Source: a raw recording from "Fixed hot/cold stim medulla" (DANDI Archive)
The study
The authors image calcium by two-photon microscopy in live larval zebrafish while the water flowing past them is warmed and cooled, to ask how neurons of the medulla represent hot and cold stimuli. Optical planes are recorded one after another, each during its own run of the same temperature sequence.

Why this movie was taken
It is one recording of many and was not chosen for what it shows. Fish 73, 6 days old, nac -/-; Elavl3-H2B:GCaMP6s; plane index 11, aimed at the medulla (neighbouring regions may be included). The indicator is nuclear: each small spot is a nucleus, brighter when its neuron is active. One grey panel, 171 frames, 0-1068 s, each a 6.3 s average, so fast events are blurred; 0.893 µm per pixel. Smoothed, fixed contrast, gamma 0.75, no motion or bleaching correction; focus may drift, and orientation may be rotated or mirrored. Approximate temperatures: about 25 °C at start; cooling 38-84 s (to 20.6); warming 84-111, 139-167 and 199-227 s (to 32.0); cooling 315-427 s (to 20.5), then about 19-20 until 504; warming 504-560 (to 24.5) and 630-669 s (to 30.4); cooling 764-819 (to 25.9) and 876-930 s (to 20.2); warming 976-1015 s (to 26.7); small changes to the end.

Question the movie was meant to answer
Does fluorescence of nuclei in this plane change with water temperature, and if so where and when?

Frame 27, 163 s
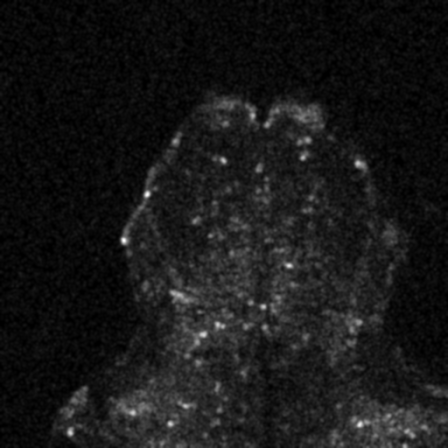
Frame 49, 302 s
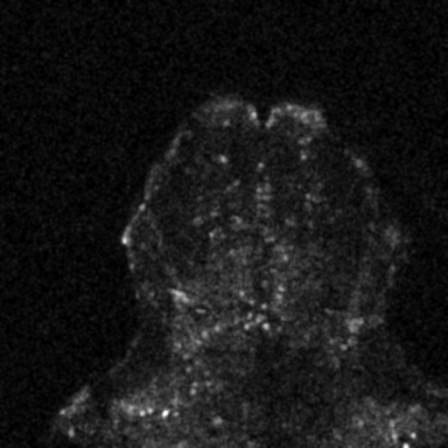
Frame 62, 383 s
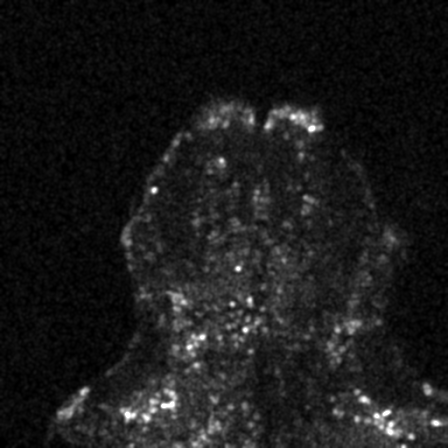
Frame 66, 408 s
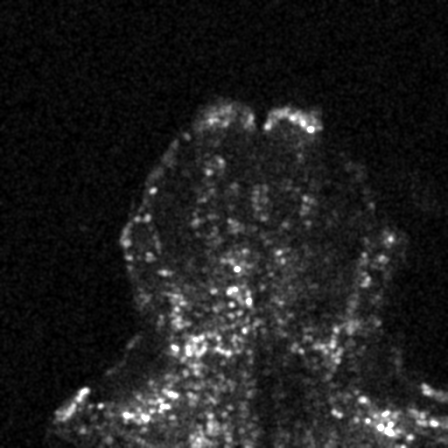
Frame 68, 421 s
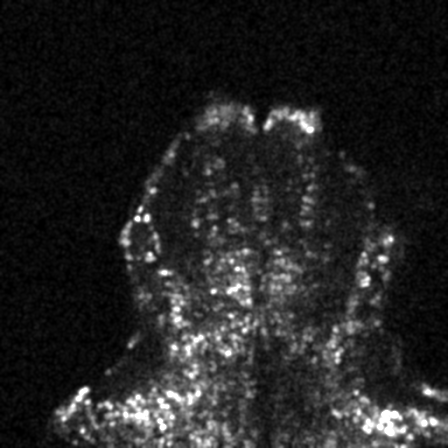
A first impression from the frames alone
Candidate warming-ramp neuron: one nucleus reappears at the same spot around every warming step. Seen: a distinct nucleus returns at nearly the same place relative to the lateral streak at 119 s (just after the first ramp), 151-163 s (second), 214 s (third), 534-547 s (fourth), 635-666 s (fifth) and 999-1005 s (sixth). It is weak or absent in the sheets at 239-302, 578-616, 697-729 and 1037 s, including much of the steady heat. The notes treat these appearances as flickers of a row and never compare them across ramps. Inference: the cell may signal rising temperature over about 22-31 °C with adaptation, against the dominant cooling response. Exceptions: it is bright at 1068 s, faint in the 182 s pause, and a moderate nucleus sits close by in some cold frames (50, 471 s). The plane moves with temperature, so a depth passage during each ramp could imitate this.

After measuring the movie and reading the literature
One hindbrain nucleus brightens during water warming steps
In one larval zebrafish, a single nucleus in the hindbrain field brightened clearly during six of seven warming steps and weakly in the seventh, at many different temperatures, and did not brighten during five slower cooling steps.

Most temperature-driven spots in this plane are brighter in the cold: 88 correlate below -0.55 with temperature, 12 above +0.55. This nucleus does something else.

What the data do not settle comes first. This is 1 nucleus in 1 fish and 1 run. Cooling was slower than nearly all warming, so indifference to cooling at equal speed rests on one warming step (504-560 s, 0.095 °C/s), where the response is borderline: 11 of 67 quiet windows reach its peak, none its mean. Swimming, flow and depth were not recorded, and at 603 s, with no warming, the nucleus brightened along with a jerk of the tissue.

What is seen: after registration, the nucleus at (217, 325) rises in 6 of 7 warming steps clearly and in 1 weakly, at 3 to 11 times the off-ramp scatter after separating its neighbours. It is below 1.6 SD in all 5 cooling steps. The warming steps start at about 19 to 29 °C, so no single preferred temperature fits. With lag and decay chosen on held-in data, warming rate predicts held-out blocks best (R2 0.58; signed rate 0.48; absolute rate above 0.1 °C/s 0.42; absolute rate 0.21). Two corrections to the first reader: the 534 s spot is mainly a neighbour, and the 1068 s 'exception' lies in a warming step. Adaptation is not needed.

Could processing make it? Averaging to 6.3 s and the slow nuclear indicator blur onset and hide brief events; they would not create brightening tied to seven separate steps. The clip runs over nearly the whole recording, so excerpting is not the cause. Lack of motion correction is the real concern, because the brain shifts with temperature. At matched in-plane position the nucleus is dim, but matched frames exist for 4 of 7 ramps, in two of them a single frame. Close neighbours fitted in the same frames do not follow warming (r at most 0.22). A depth shift is unlikely, not excluded.

Picking the best of many inflates it somewhat. With free lags the margin over the shifted-stimulus maximum is 0.80 against 0.71, and the next spots reach 0.75. Two others hit six of seven, so it may be the clearest of a small group. None of five other fish gave seven of seven, in other planes.

Flies have neurons tracking rate of temperature change (PMC10624821). From memory, derivative-like heat cells exist in zebrafish hindbrain, in papers I could not open. I judge this a credible warming-driven cell of a known kind. Rate-matched warming and cooling, tail recording and adjacent planes would decide the rest.

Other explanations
Swimming, arousal or a flow cue accompanying warming (about 18%). For: at 603-610 s, with no warming, a 1.16 px jerk and field-wide brightening go with 5.4 and 4.2 SD in this nucleus. Against: across the movie the jerk correlation is 0.19 and global-event correlation -0.06; the global peaks at 82 and 421 s give -0.2 and -0.8 SD. No swim record, so open.
Depth or hysteretic tissue shift (about 8%). For: drift follows temperature (|r| 0.85-0.94), drift speed follows warming rate (-0.73); displacement alone fits R2 0.43 in-sample (0.19 cross-validated). Against: position-matched off frames are dim in 4 of 7 ramps (10, 8, 1 and 1 frames); ramps 1, 4 and 6 have no match within 0.45 px. Axial position unmeasured.
Cell that responds to any fast change, not to warming as such: counted within the neuronal explanation, not excluded.
Neighbour bleed-through (about 2%): affects ramps 1 and 4, not the rest.
Chance selection (about 2%): see tried_and_rejected for the stricter null.

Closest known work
Nearest opened: PMC10624821 (passages): Drosophila second-order thermosensory and lateral-horn neurons track the rate of temperature change independent of absolute temperature. Same: change rather than level. Differs: insect, electrophysiology, respond to heating and cooling, lateral-horn threshold about 0.2 °C/s. Left as new: one vertebrate hindbrain example with no response to the (slower) cooling steps.
PMC4843090 (opened; search terms matched nothing, only its search opening was read): insect review, cockroach receptors excited by cooling and inhibited by warming.
PMC13121368 (opened): zebrafish activity mapping after acoustic stimuli; it cites Palieri 2024 (PMC10849091, not openable) on preoptic area and habenula in temperature navigation. No warming-rate cell in the passages shown.
From memory only, a lead and not a test: Haesemeyer and colleagues' zebrafish heat papers (about 2018-2019), with heat-ON/OFF and adapting or derivative-like hindbrain cells; not found or openable.

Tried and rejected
Temperature level as driver (cross-validated R2 -0.10). In-plane displacement as sole driver (0.19; kNN r 0.25). Bleed-through as the whole effect. Adaptation as a required element.
Selection, stricter than I first reported: at the fixed lag tuned on this cell it leads 501 spots (0.80, next 0.63, null max 0.55). When every spot may choose its lag and decay, the margin shrinks: 0.80 against next 0.75, 0.73, 0.72 and a shifted-stimulus maximum of 0.71 (766 spots, 21 shifts). It is 1 of 766 with seven of seven at this threshold; two others hit 6 and four hit 5; under shifts none hit 6 or more.
Displacement added to warming rate lowered cross-validated R2 from 0.63 to 0.40, so it did not help. Movie other5 drifts by 5 px SD, so its negative is weak.

